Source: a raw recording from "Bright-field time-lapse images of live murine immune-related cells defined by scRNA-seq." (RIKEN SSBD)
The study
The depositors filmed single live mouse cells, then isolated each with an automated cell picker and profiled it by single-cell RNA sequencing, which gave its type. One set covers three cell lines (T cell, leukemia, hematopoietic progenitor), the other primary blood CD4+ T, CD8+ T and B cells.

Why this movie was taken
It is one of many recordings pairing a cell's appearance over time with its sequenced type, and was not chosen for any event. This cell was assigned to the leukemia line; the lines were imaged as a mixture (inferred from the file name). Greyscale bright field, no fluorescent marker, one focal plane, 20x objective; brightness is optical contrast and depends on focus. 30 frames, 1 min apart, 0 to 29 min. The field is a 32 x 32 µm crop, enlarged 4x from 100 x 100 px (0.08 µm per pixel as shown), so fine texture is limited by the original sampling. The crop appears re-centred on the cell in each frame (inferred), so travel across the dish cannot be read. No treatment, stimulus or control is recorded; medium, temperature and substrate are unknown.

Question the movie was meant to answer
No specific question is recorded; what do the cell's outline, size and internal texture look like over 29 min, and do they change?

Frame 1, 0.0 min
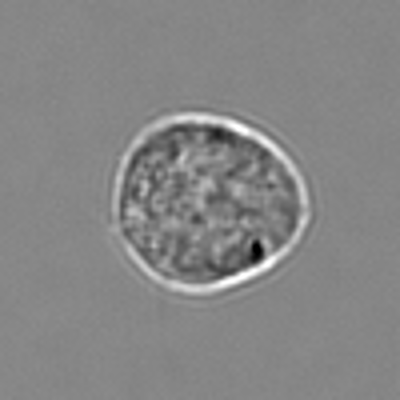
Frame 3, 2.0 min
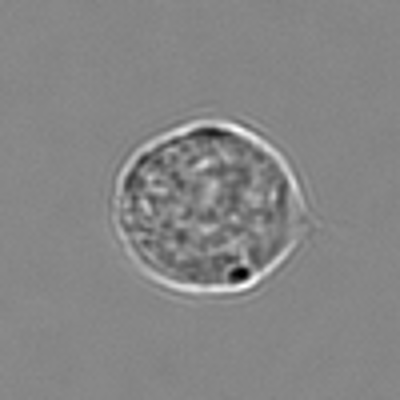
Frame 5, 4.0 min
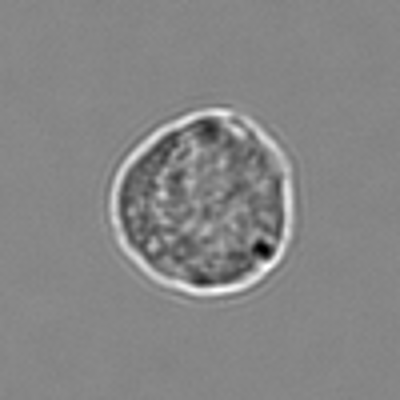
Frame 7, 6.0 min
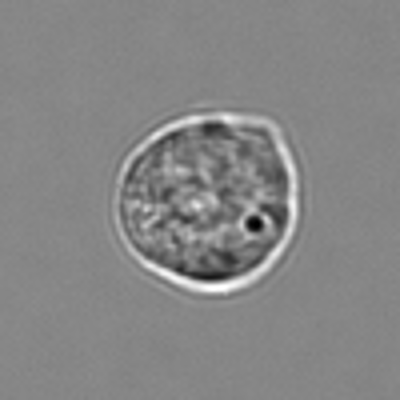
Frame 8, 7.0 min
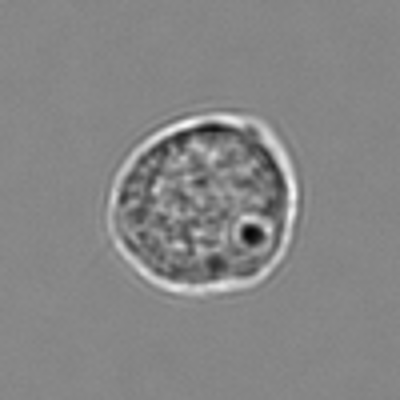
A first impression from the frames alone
A lasting internal polarity persists although no stable front forms. Coarse, bright-and-dark granules mark the same side of the cell in many frames (for example 0, 3 to 6, 8, 18 to 21 and 23 to 29 min), while the other half usually looks smoother. The dense body stays in or close to the smoother half throughout, ranging from that half's edge to near the cell centre, and never clearly enters the granular half. The notes describe this asymmetry only at 29 min. The cell may therefore hold a stable organelle axis (inference: an eccentric nucleus with organelles gathered to one side, perhaps around the centrosome) that its brief protrusions do not reset. The granules turned by about 20° at 10 min, yet the asymmetry remained later, so rotation seems limited or reversed. A tilted focal plane or directional shading could imitate part of this.

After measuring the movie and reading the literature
Grainy side of a leukemia cell stays put
In the one cell filmed here, a nearly round leukemia cell, one side stayed more finely grained than the other in all 30 frames of a half-hour movie while a dark spot moved around on the smoother side; what causes it is not known.

What is missing comes first. No dye, z-stack or second cell from this plate exists, so the cause cannot be tested. The comparison that the title needs, texture direction steadier than protrusions, is inconclusive: 0.88 against 0.61 over nine protrusion frames judged by eye, with an interval that includes zero.

What is seen, in one cell: a nearly round mouse leukemia cell has finer optical grain on its left in 30 of 30 frames. The direction (169 deg) has concentration 0.90 and is similar in both halves of the movie. It exceeds a random-texture null in every frame and reverses when the images are flipped. Only fine grain behaves so; the coarsest band favours the left in 12 of 30 frames, which corrects the first reader. It is a gradient, not two sharp halves.

A dark body stays on the smoother side in 30 of 30 frames, sometimes close to the midline. It travels through about 130 deg without the texture following, so its movement is not rotation of the whole cell. Single grains are barely traceable from minute to minute (0.40 against 0.35 by chance); a region lasts, not a visibly fixed set of granules.

Of five other movies, one migrating leukemia cell has a clear steady side, one T cell a doubtful one, and three none. The T cell also points left, which would suit a fixed optical direction; a leukemia cell that rounds up points right, and rim shading differs among movies, which speaks against it.

The likeliest reading is ordinary architecture: an off-centre nucleus with small organelles on the other side. This is inference. The main rival is a focus or thickness gradient: the left rim is dimmer and the opposite rim broader. Texture does not covary with rim width or sharpness, and keeps its direction in the 26 frames where the rim is sharper on the right, but one focal plane cannot settle it.

The record carries no paper and none was found. The nearest opened work shows, in drug-treated leukemic T cells, a lasting surface patch beside transient protrusions; another shows an internal axis out of step with protrusions in adherent cells. Resting T cells are described with organelles around the nucleus, which does not favour a one-sided arrangement. What remains new is a single undrugged, unlabelled cell. Nothing here shows that an internal axis resists protrusions, and the result should not be extended to leukemia cells in general.

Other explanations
1. Focus or thickness gradient (tilt, or a thinner left side showing finer detail), about 27%. For: left rim dimmer (169 vs 203), right/upper rim broader (29 deg, R 0.82) and itself a steady asymmetry, and fine and coarse texture point different ways. Against: no frame-by-frame correlation with rim width (0.14, -0.10) or rim sharpness (0.06, -0.04); rim sharper on the right in 26/30 frames, where texture R is still 0.91. Rim gradient also depends on contrast, so a single plane cannot exclude this.
2. Fixed optical direction of the microscope, about 10%. For: T cell 1_41 also points left (-176 deg, R 0.72), and 7_95 has a weak left mean (161 deg, R 0.23). Against: leukemia 8_49, round in its second half, points to 12 deg (R 0.51), 11_14 to 49 deg; rim-brightness directions differ among movies (-5, 30, -130, 98, -61, -90); in 1_41 R drops to 0.33 with a larger mask. No same-plate control.
3. Halo leakage, body masking or code bias, under 3%: erosion, radial detrending and symmetric masks keep it, flips reverse it.
Whole-cell rotation: body and texture do not turn together, so the body's movement is not rigid rotation of the whole cell.

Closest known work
Nearest: PMC2808253 (opened), leukemic CCRF-CEM T cells: centrosome behind the nucleus in migrating cells; with nocodazole, small protrusions are transient while ICAM-3 stays in one patch in about 80% of cells. Same: a one-sided marker with unstable protrusions. Differs: drug-treated, fixed staining, surface marker. Left as new: only that an undrugged, unlabelled, near-round leukemia cell (1 cell) shows a one-sided fine texture for 29 min.
PMC8963884 (opened): RPE1 cells; nucleus-Golgi axis followed beside protrusions, trafficking lags by about 20 min. Same: internal axis and protrusions can be out of step. Differs: adherent epithelial, labelled, many cells.
PMC13503823 (opened): mouse CD8+ T cells; organelles lie around the nucleus in round resting cells and move to the uropod after CCL19. Same: one-sided organelles in leukocytes. Differs: round resting cells there are not described as one-sided, which goes against assuming it here.
PMC4802043 (opened): centrosome tethered to the nucleus in resting lymphocytes. Same: a possible basis. Differs: no texture time course.
PMC7010256 (not opened, abstract only): 10-38% of CLL cells polarise spontaneously.

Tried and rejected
Coarse-grain version of the claim. Steadier-than-protrusions test (inconclusive; automatic detector missed most protrusions seen by eye, so its 3-frame result does not count as a negative). Texture locked to the dark body (0.01) or to the shape offset (R 0.30). Rim width and rim sharpness as cause (no covariance). Following grains to measure rotation (0.40 vs chance 0.35). A wider first band gave R 0.75, 28/30 frames. The zone at 22 px erosion is rim-contaminated (R 0.74). In frame 30 the body finder jumped to a rim spot; corrected in checks, not in checks.
Projection, averaging, excerpting: one focal plane, no projection or frame averaging, no frames dropped per the record, and all frames differ. Fourfold bicubic enlargement limits the finest band to near-native pixels but has no side preference. The re-centred crop removes travel across the dish and, being a crop, hides field position, so a field-dependent optical effect cannot be checked.

